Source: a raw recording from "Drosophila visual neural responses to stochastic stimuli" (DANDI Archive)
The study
The authors image neurons of the motion-detection circuit in the optic lobe of living fruit flies by two-photon microscopy during visual stimulation. They alter ion channel expression or block synaptic output in single cell types to ask how the timing of excitatory and inhibitory inputs sets the speed tuning of the direction-selective cells T4 (light edges) and T5 (dark edges).

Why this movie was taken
It is one of many recordings across genotypes, not chosen for what it shows. This female (T4T5_GC6f_CT1_TNT) has GCaMP6f in T4 and T5 (brighter when calcium rises) and tetanus toxin blocking synapses of CT1, an amacrine cell that inhibits T4. Left panel: fluorescence, fixed contrast. Right panel: dF/F against each pixel's 25th percentile in the clip, -53.4% (black) to +566.6% (white). The clip is the first 780 of 12762 raw frames, 4 averaged per frame: 195 frames, 0 to 59.69 s, about 0.31 s apart (stated rate 13 Hz; a series header says 3 Hz, taken as an error). 1 px smoothing, enlarged 2x; no scale; orientation uncertain. Stored frames appear already motion-corrected, which can leave black margins and jumps. Stimulus identity and times are not stored; horizontal stripes or uniform flicker are probably stray stimulus light.

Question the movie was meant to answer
Does T4/T5 calcium fluorescence change during this clip and, if so, where and when, as distinct from noise, movement or stray light?

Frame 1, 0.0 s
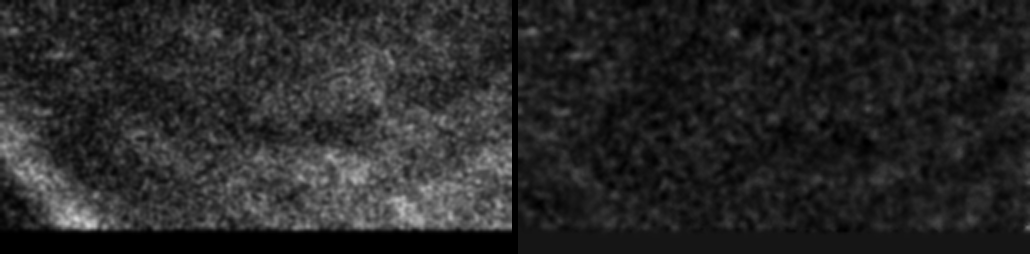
T4 and T5 cells are the fly's first strongly direction-selective motion neurons. In the known anatomy, T4 dendrites lie in medulla layer 10 and T5 dendrites in the first lobula layer, and both send axons to four lobula plate layers, one for each preferred direction. Each dendrite compares excitation and inhibition from neighbouring points in visual space, arriving with different delays. Depolarization then opens voltage-gated calcium channels, and GCaMP6f brightens. CT1, a wide-field GABAergic amacrine cell whose terminals work largely as independent columnar units, supplies part of the inhibition. With tetanus toxin cleaving its synaptobrevin, CT1 should release little GABA, so the experiment asks how T4 and T5 responses and speed tuning change without it.

At the start the population looks near rest. The neurites carry dim, grainy fluorescence, and dF/F is close to baseline nearly everywhere, with no coherent active patch. Resting GCaMP outlines a narrow curved band at the lower left, separated by a darker gap from a broader, patchy neuropil. The band may be a dendritic layer and the broad region lobula plate terminals, but without known orientation this is a guess. Brightness here reflects indicator amount and neurite density as well as calcium, so the band's brightness alone does not show activity.

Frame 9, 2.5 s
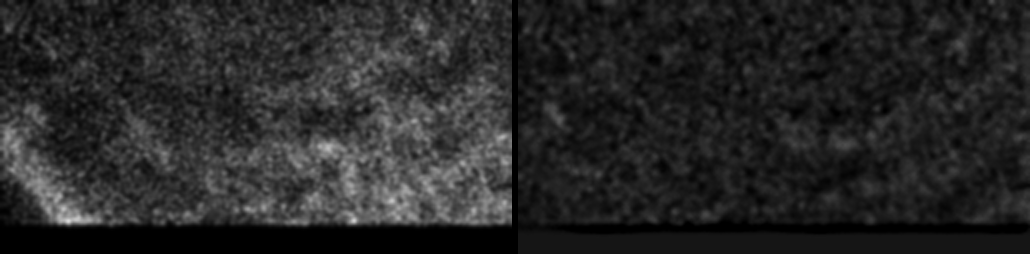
The T4 and T5 population stays near rest, with no clear calcium response in the first 2.5 s. The neurites keep their dim, grainy GCaMP6f fluorescence, and dF/F stays close to baseline through 2.2 s. At 2.5 s faint patches appear beside the curved band and in the broad neuropil. They are weak, present in only this frame, and coincide with a small shift of the tissue, so bright neurites moving over darker pixels could explain them as well as calcium entry could.

The quiet suggests that few cells are receiving the coincident, well-timed excitation needed to open many calcium channels, perhaps because no effective moving edge is crossing their receptive fields. Blocking CT1 output has therefore not produced obvious bursts of calcium here. A steady rise in resting calcium would be hidden, however, because dF/F is measured against this same fly's own baseline, and there is no control animal to compare.

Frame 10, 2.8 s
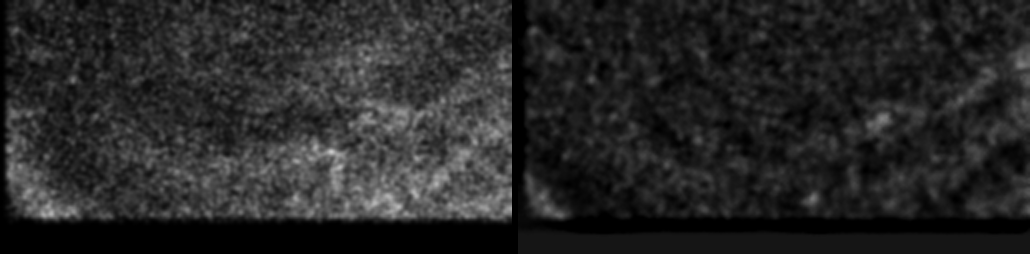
The tissue moved over this interval, probably because the fly itself moved (muscle or gut contractions commonly shift the brain in live flies), and T4 and T5 show no secure calcium response. The curved band lies farther toward its outer side, and its brightest part is no brighter than before. The dF/F increase at its outer edge therefore fits GCaMP-filled neurites moving onto pixels that are normally dark. The band's fine texture also changed, so some tissue may have moved in depth.

The faint patches from 2.5 s did not persist in place, which favours movement over calcium entry for them too. In the broad neuropil, a thin oblique streak and a small spot now stand above baseline. Local calcium entry into a strip of terminals could produce this, but so could a displaced neuropil edge. A real response should persist or decay smoothly at the same anatomical site once the tissue settles.

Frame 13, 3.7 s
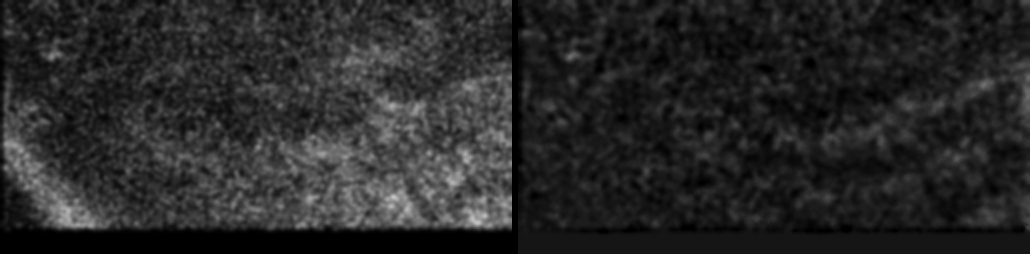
T4 and T5 still give no secure calcium response, and the tissue is partly settling after the movement. By 3.1 s the curved band is back from its outward displacement and sharply defined, and the dF/F rise along its outer edge is gone. This supports the earlier reading that GCaMP-filled neurites had simply moved over dark pixels. The compact spot in the broad neuropil also vanished within one frame, so it does not count as a sustained response.

The oblique streak is less easily dismissed: it nearly fades at 3.1 s, then returns by 3.7 s as a longer, weak line. It follows the border of the broad neuropil, whose outline and internal texture are still changing, so a shifted edge or a new depth is the likeliest cause. Weak calcium entry into a strip of terminals remains possible. A small spot above the band, seen from 3.4 s, changes position by 3.7 s and may be a neurite drifting through the imaging plane.

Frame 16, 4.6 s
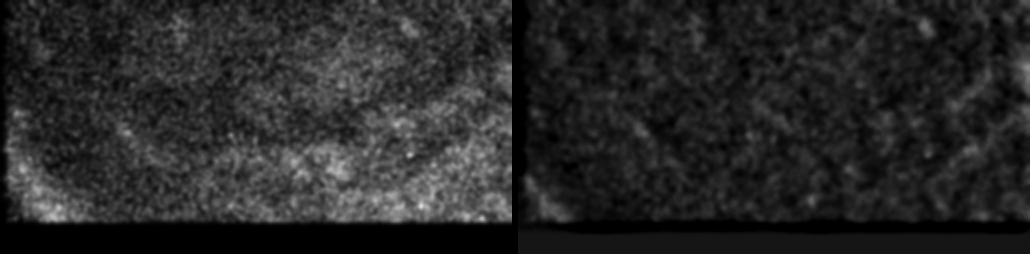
T4 and T5 stay near rest, and a second tissue movement follows a brief still period. At 4.0 and 4.3 s the curved band is back in its usual place and dF/F is almost flat. The oblique streak is gone by 4.0 s, just as the broad neuropil again separates into strips with a darker gap between them. This makes the weak calcium entry I left open at 3.7 s less likely: the streak depended on where the tissue sat.

At 4.6 s the band lies outward again, and dF/F rises along its outer edge as it did at 2.8 s. Thin lines along the neuropil strips, a short line between band and neuropil, and a small spot appear in the same frame. Visual drive could activate several layers together, but simultaneous thin rises at borders fit GCaMP-filled neurites moving onto darker pixels, probably because the fly moved again. The spot may be a neurite entering the imaging plane.

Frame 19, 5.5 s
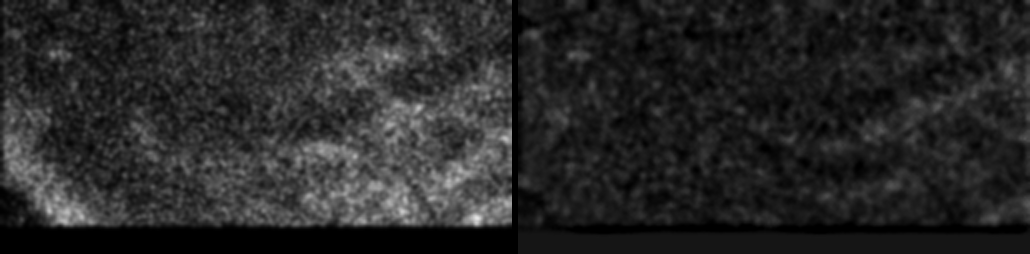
T4 and T5 remain near rest, and the second movement reverses without leaving a calcium signal. By 4.9 s the curved band is back from its outward position, and the rises along its edge, the neuropil lines and the spot have all gone within about 0.3 s. GCaMP6f usually takes a few hundred milliseconds to dim after calcium falls, so a real response would probably have left a fading trace at some of these sites. Their joint disappearance strengthens the movement explanation.

At 5.5 s a weak oblique streak appears along a strip of the broad neuropil, while the band shows no matching rise. Calcium entry confined to one layer of terminals could look like this. However, the neuropil has also rearranged into strips with darker gaps between them, so the streak more likely marks a shifted border or a new depth. A faint spot above the band changes position between 5.2 and 5.5 s, as a drifting neurite would.

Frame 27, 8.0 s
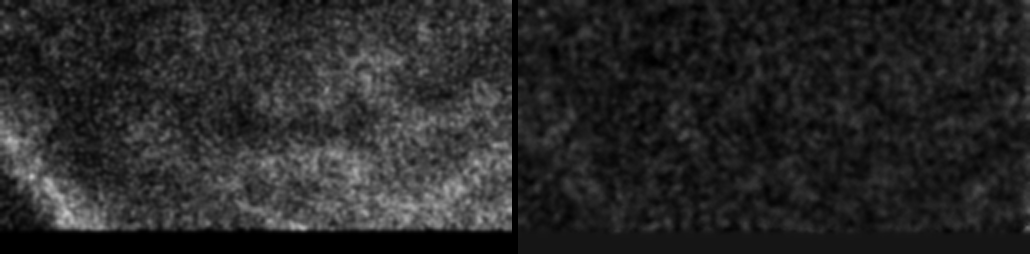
T4 and T5 show no secure calcium response, and by 7.7 to 8.0 s dF/F is again almost flat. The oblique streak in the broad neuropil is gone by 6.2 s, starts to return at 6.5 s, stays clear from 6.8 to 7.4 s with a second, roughly parallel line, and has faded by 7.7 s. While these lines are bright, the strips between them darken and the small spot above the curved band reappears, yet the band itself does not clearly brighten.

Visual drive confined to some terminal layers could raise calcium in strips, and three frames is long enough for a GCaMP6f signal. But the neuropil sits displaced during just these frames, most strongly at 6.8 and 7.1 s, and gains are paired with losses. With the returning spot, this fits the tissue revisiting a similar displaced position or depth, probably as the fly moves. The spot returns close to its 5.5 s site, so it is better read as a neurite repeatedly brought into the plane than as one drifting steadily. By 8.0 s the tissue is back near its usual place and the lines have gone with the displacement.

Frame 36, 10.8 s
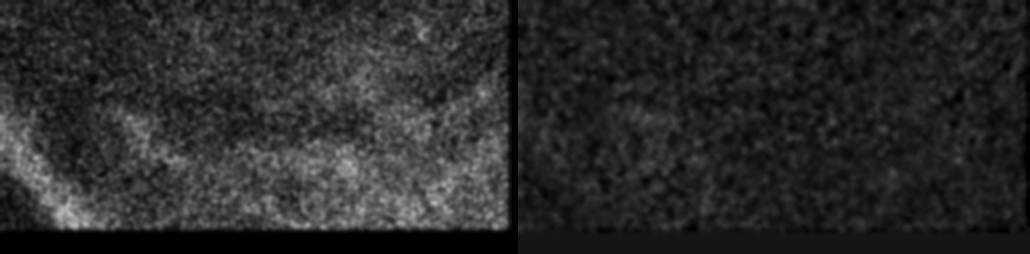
T4 and T5 stay near rest through most of this interval, the longest quiet stretch so far, with dF/F almost flat across both the curved band and the broad neuropil. The tissue now holds nearly still, so the absence of streaks supports the view that the earlier ones came from displacement.

The one candidate is a short oblique strip of neurites at the neuropil's end nearest the band. It is faintly outlined from 8.6 s, and at 10.8 s a weak, diffuse dF/F rise, roughly double its earlier level, lies over its end nearest the band. The surrounding anatomy does not shift between 10.5 and 10.8 s, so calcium beginning to enter local terminals is somewhat likelier than neurites coming into focus, though one weak frame cannot settle it.

From about 9.8 s a very faint, even glow also begins to rise across the field, in dark gaps as much as in neurites. Other flies in this study show a similar rise within a second or two of this time, so it is probably stray light from a brightening stimulus, not calcium.

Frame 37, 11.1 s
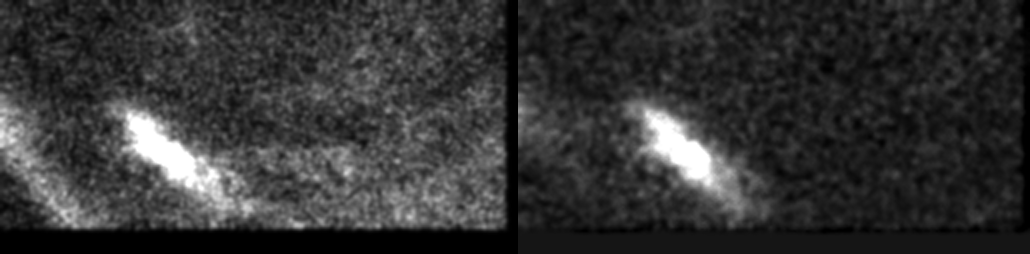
A local group of T4 and/or T5 neurites now shows the first convincing calcium response. The oblique strip flagged at 10.8 s goes from near baseline to about +400 to +450% over its first half within one 0.3 s step, with much of its brightest part at or near the top of the dF/F scale and a weaker tail along the same line. The distant neuropil keeps its position, so movement does not explain it. Stray light should not follow this anatomical strip.

Probably a moving edge crossed the receptive fields of neighbouring cells sharing a preferred direction, opening calcium channels in their terminals within one lobula plate layer. The faint rise at 10.8 s was probably the onset. The even background light began to rise about a second earlier, which suggests a bright edge sweeping the screen. T4 detects light edges and T5 dark ones (PMC7069908), so T4 is the likelier source, though the indicator is in both.

The band's upper part brightens moderately, to about +130%, probably an early dendritic signal. Whether losing CT1 inhibition enlarged the response cannot be judged without a matched control.

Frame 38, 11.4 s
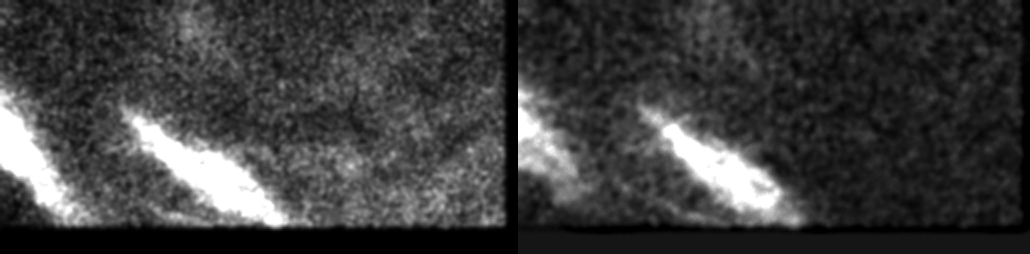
The calcium response spreads along the strip of T4 and/or T5 neurites and now strongly recruits the curved band. In 0.3 s the strip's far half, only a tail at 11.1 s, rises to about +300 to +540%, while its starting end slips from about +450 to +360%. Because neurites in these layers are arranged retinotopically, this progression probably reflects an edge moving across neighbouring receptive fields, with early cells beginning to recover.

The band reaches about +440% in its upper part and fades toward its lower end. If it holds dendrites of the strip's cells, its apparent lag need not be a real delay: the image edge cuts the band off, so dendrites matching the strip's starting end may lie outside the field. A thin curved process between band and strip also brightens, as axons joining dendrites to terminals would, although scattered light adds to the haze there.

A third site responds weakly: a diffuse patch of neuropil beyond the strip's starting end reaches about +120%, so it may belong to other cells or another layer. The neuropil farthest from the band stays at baseline, which argues against uniform stray light and fits selective drive.

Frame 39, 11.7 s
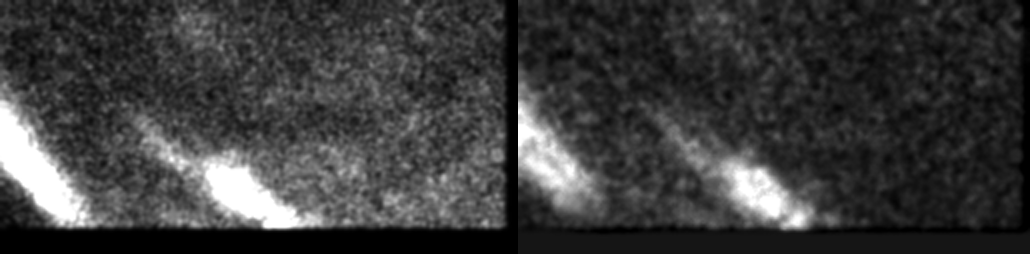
The calcium response is now travelling along the strip of T4 and/or T5 neurites, with recovery following behind it. In 0.3 s the strip's first quarter falls from about +360 to +120% and the next quarter from about +520 to +215%, while the far half stays above +400%. The distant neuropil hardly shifts and keeps its texture, so movement or focus is unlikely to explain the trailing edge. This strengthens the reading that dimming at the starting end at 11.4 s was early recovery.

In the curved band, strong dF/F now reaches farther toward its lower end, while its upper part remains active near +420 to +440%. Both structures thus progress in the same direction, and the band now brightens in step with the strip's far half. That is what dendrites and terminals of the same retinotopic cells should do as an edge crosses their receptive fields, though the match does not prove identity.

The diffuse patch beyond the strip's starting end persists near +100%; the neuropil farthest from the band stays at baseline, so the drive remains selective. Fast local recovery shows that calcium here can still fall quickly with CT1 output blocked.

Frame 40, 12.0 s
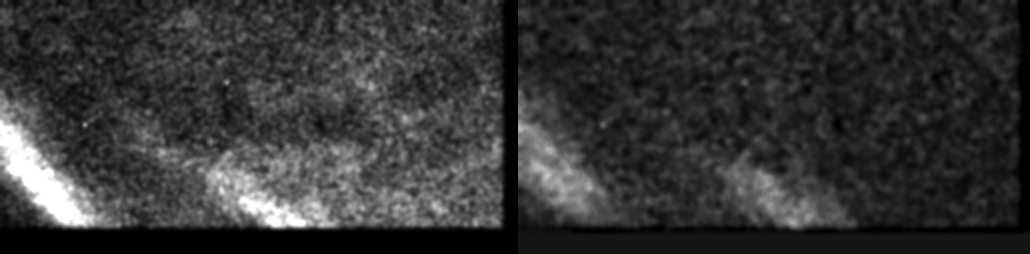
The T4 and/or T5 response is now declining in both structures, with no newly recruited site as strong as those it leaves behind. The strip's far half drops from near the top of the dF/F scale to a moderate, patchy signal in 0.3 s, and the half that responded first is close to baseline. The curved band dims along its length, most completely in its upper part, so its remaining signal lies toward the lower end.

Probably the edge has left these receptive fields or stopped, calcium channels have closed, and pumps and buffers are clearing calcium while GCaMP6f unbinds it. Residual signal where activity arrived last fits staggered recovery. The strip's faint signal reaches slightly farther along its axis, but the neuropil texture has also changed, so movement could explain that extension, and a depth change could exaggerate the shared drop. The band still looks very bright in raw fluorescence because the fixed contrast saturates there; dF/F shows its decline.

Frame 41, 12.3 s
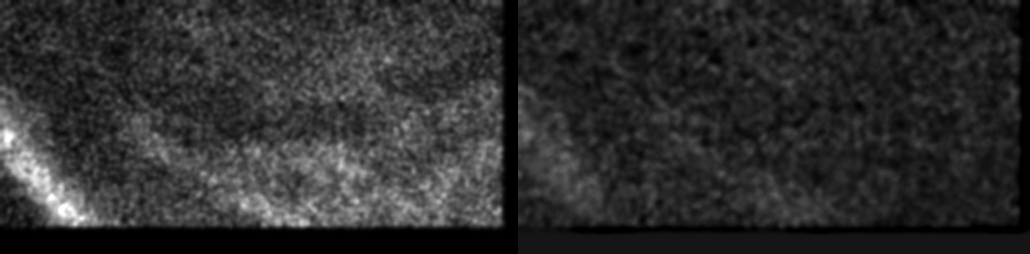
The T4 and/or T5 response is now almost over, about 1.2 s after its clear onset, and no new group of neurites has taken it up. In 0.3 s the strip falls from a moderate signal to a faint trace at its far end, and the curved band drops to a weak, diffuse dF/F along its length. Raw fluorescence in the band no longer saturates, with its brightest patches mostly toward the lower end, where activity arrived late.

Both structures remain visible in place, and the surrounding neuropil keeps similar brightness, so loss of focus is unlikely to explain most of the drop. Calcium clearance and GCaMP6f unbinding after the drive ended are the likelier cause. With CT1 output blocked, this response still ends without obvious lingering or re-excitation, so other inhibition, or simply the loss of excitation, is probably enough to stop it. Whether recovery is slower than normal cannot be judged without a control.

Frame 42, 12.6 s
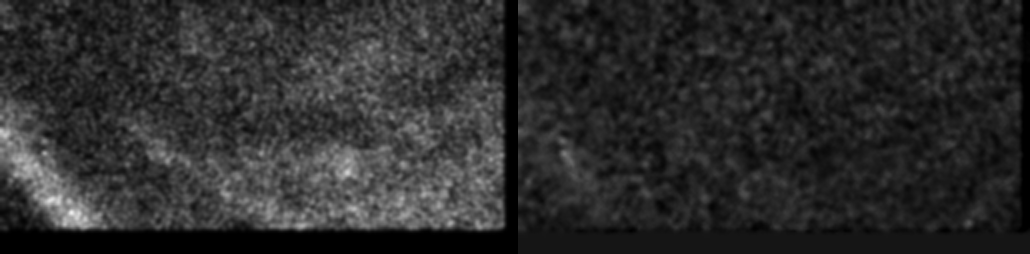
The strip of T4 and/or T5 neurites has returned to near baseline about 1.5 s after its clear onset, while the curved band lags behind it. The strip's faint far-end trace is gone from dF/F. The band loses about half of its remaining diffuse signal but still stands roughly 30 to 50 points above its level before the response, and its raw fluorescence falls to a softer, grainy glow. The fall is now slow compared with the drop from 11.7 to 12.3 s, as expected when GCaMP6f releases the last of its calcium. A small part of the remaining elevation is shared by dark gaps and so is probably stray light. The band's lower end is still the brightest in raw fluorescence but shows little dF/F, so that brightness now mostly reflects indicator and neurite density.

A short, weak dF/F streak remains on the band's inner edge, where two small spots appear in the raw signal. It may be the last of the calcium signal in a few neurites or a neurite shifted slightly into the plane.

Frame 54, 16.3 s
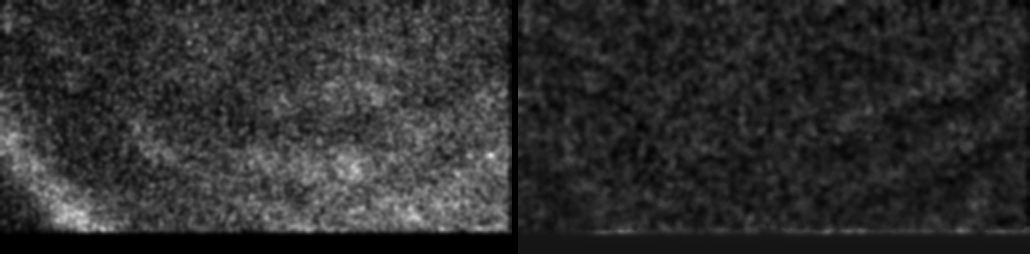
T4 and T5 are back at rest, and no second calcium response follows in the 3.7 s after the first. The curved band reaches its earlier level within about half a second, once background light is allowed for. The oblique strip that responded at 11.1 s stays faintly visible in raw fluorescence without a new rise, so these neurites are at least partly in the plane and their silence supports the reading that calcium really fell. The weak streak on the band's inner edge fades by 13.2 s and is gone by 13.8 s.

The whole field keeps a faint, even glow that finished rising near 13 s and then holds steady. Dark gaps and dense neurites gain about equally, and other flies show a similar plateau at this time, so it is probably stray light from a stimulus that has become and stayed bright. A bright edge has thus probably finished crossing, leaving little motion to drive these cells. With CT1 output blocked, they show no rebound or spontaneous bursting here.

At 16.3 s the tissue has shifted again: faint lines in the broad neuropil pair with darker ones, which displaced strip borders explain better than calcium entry.

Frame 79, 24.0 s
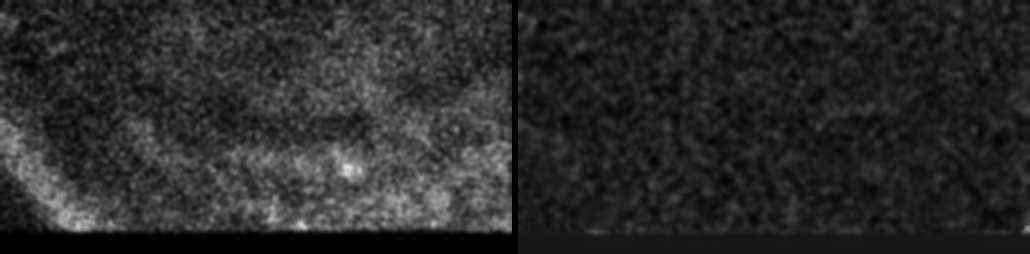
T4 and T5 stay at rest through these 7.7 s, with no calcium response comparable to the one at 11.1 s. The oblique strip that responded then stays faintly visible, and the curved band keeps its resting glow, without a local rise in either. The faint paired lines seen in the broad neuropil at 16.3 s are gone by 17.5 s, as expected if strip borders had only been displaced.

The stimulus was probably not still, however. The even background light holds until about 21 s and then falls, reaching half by about 23 s, at the same time as in other flies. A dark edge may therefore be replacing the bright field. Dark edges drive T5 rather than T4 (PMC7069908), so silence here would fit a strip and band dominated by T4, or an edge that misses these receptive fields or moves in a non-preferred direction.

At 24.0 s a compact spot in the neuropil looks brighter, but only by about a tenth, where resting fluorescence was already high, so it is probably a dense cluster of neurites sampled slightly differently. Even with CT1 output blocked, these cells stay quiet through a change in light.

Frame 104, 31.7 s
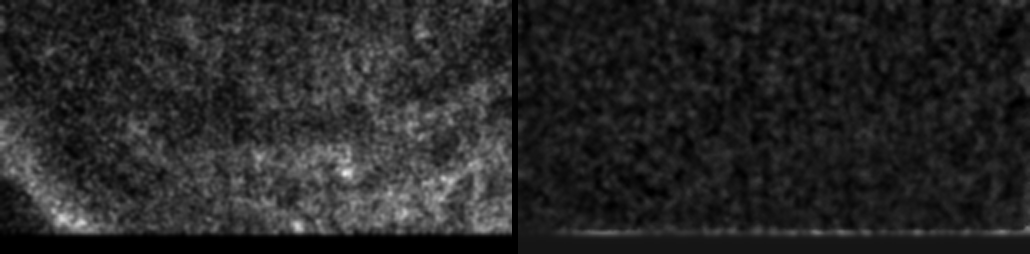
T4 and T5 stay at rest for another 7.7 s, with dF/F near baseline in the curved band, the broad neuropil and the oblique strip that responded at 11.1 s. That strip is still faintly outlined for most of the interval, so its cells have probably not simply left the plane.

The even background light finishes falling near 25 s and then stays low, so the screen is probably dark and still, with no edge to excite these cells. Their quiet shows that blocking CT1 output produces no visible spontaneous activity here.

What changes is anatomy. In the neuropil farthest from the band, an oblique line of neurites sharpens from about 27.7 s, and by 31.7 s it looks thin and branched beside darker gaps. It has no matching dF/F rise, so small changes in depth or position exposing a layer border or neurite bundle are likelier than calcium entry. The compact spot from 24.0 s dims and returns at nearly the same site, also without a clear dF/F rise, which supports the dense neurite cluster reading. The bright dF/F line at the image margin is a registration effect.

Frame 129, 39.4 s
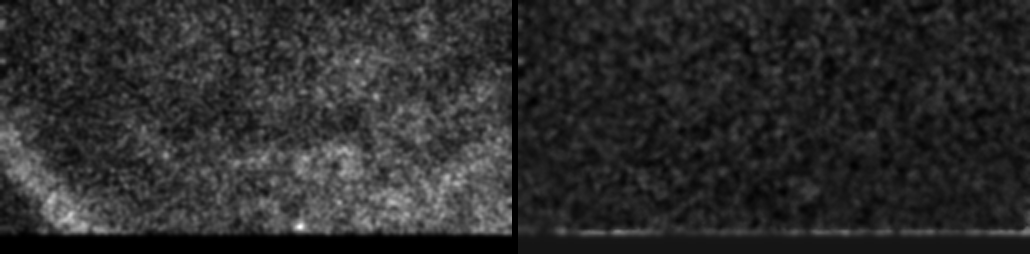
T4 and T5 are quiet for most of these 7.7 s, but one small group of neurites in the neuropil farthest from the band brightens at 36.0 and 36.3 s. It rises from about +15 to +75 and then +60% dF/F, and is back to baseline by 36.6 s. Neighbouring neuropil hardly changes and the tissue does not shift enough to explain it. A brief calcium response is therefore the likelier reading, with a dense neurite passing through the plane still possible.

The timing favours a visual cause. The even background light rises again from about 34.5 to 37 s, as in other flies, so a second bright edge is probably crossing the screen. In an unmanipulated-driver fly of this study, activity sweeps one way during the first brightening and the opposite way during this one. The oblique strip and curved band, which answered the first, show no response now. Opposite motion could spare a strip serving one direction. It explains the band less well, because that fly's band answers both sweeps, so this edge may also miss the receptive fields sampled here.

The line of neurites in the same region blurs and sharpens repeatedly without a matching rise, as small depth or position changes would produce.

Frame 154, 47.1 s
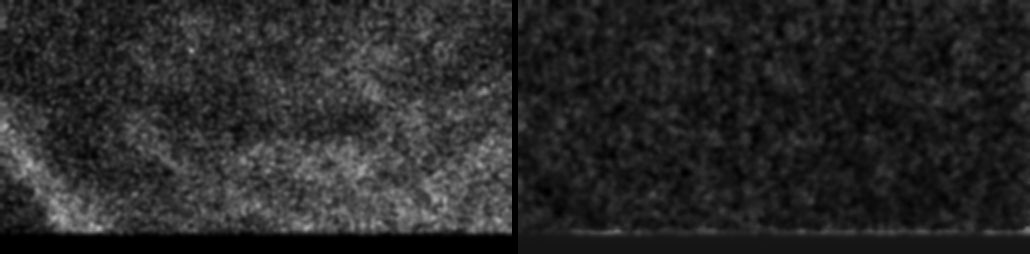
T4 and T5 remain at rest for another 7.7 s, with no local rise in the curved band, the broad neuropil or the oblique strip that responded at 11.1 s. That strip is still faintly outlined at 47.1 s, so its silence is unlikely to mean that it has simply left the plane.

The even background light stays high until about 46 s, so the screen is probably bright and still for most of the interval, giving these cells little to detect. It then falls, reaching half by about 47 s as in other flies, and still no local response appears. With CT1 output blocked, the strip and band have now been quiet for about 34 s, although the light has changed more than once.

The dense neurite cluster in the neuropil is compact at 40.6 s, looser at 41.8 s, compact again at 43.1 and 44.6 s, then soft by 45.8 s. At 44.6 s the neighbouring strips and dark gaps sharpen too. Small changes in depth or position explain these joint changes better than calcium entry. The spot at the neuropil's cut edge fades, weakly returns and is lost, also without a sustained response.

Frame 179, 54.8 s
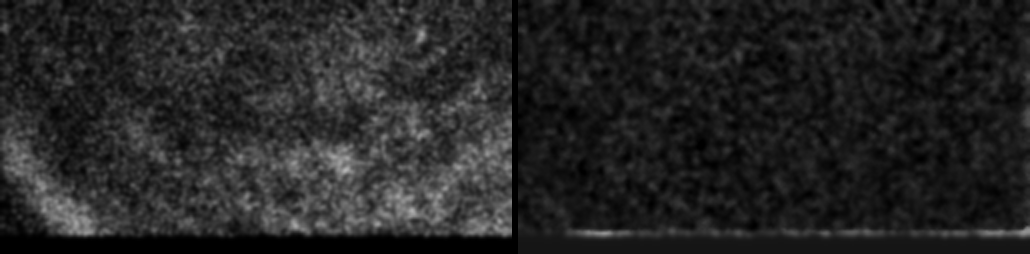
T4 and T5 stay at rest for another 7.7 s, with no calcium response in the curved band, the broad neuropil or the oblique strip that responded at 11.1 s. That strip stays faintly outlined, so its neurites are probably being sampled while silent. The even background light finishes falling by about 49.5 s and then stays low, so a dark edge has probably crossed without exciting the cells sampled here, and the screen is then dark.

The band itself changes mainly with position. From about 47.7 to 52 s it looks wider, gaining on its inner side while its lower outer edge dims, as a slight inward shift would produce; its total signal grows by only some 10 to 15%. Near 52.3 s it moves outward and a thin, weak dF/F rise follows only its outer edge. The band stays mostly outward afterwards and the faint edge line is still seen at 54.5 s, so this is a more lasting displacement than those at 2.8 and 4.6 s.

A small spot in the far neuropil stays near one site from 53.5 to 54.8 s, without a secure dF/F rise, so it is more likely a neurite brought into the plane than calcium entry.

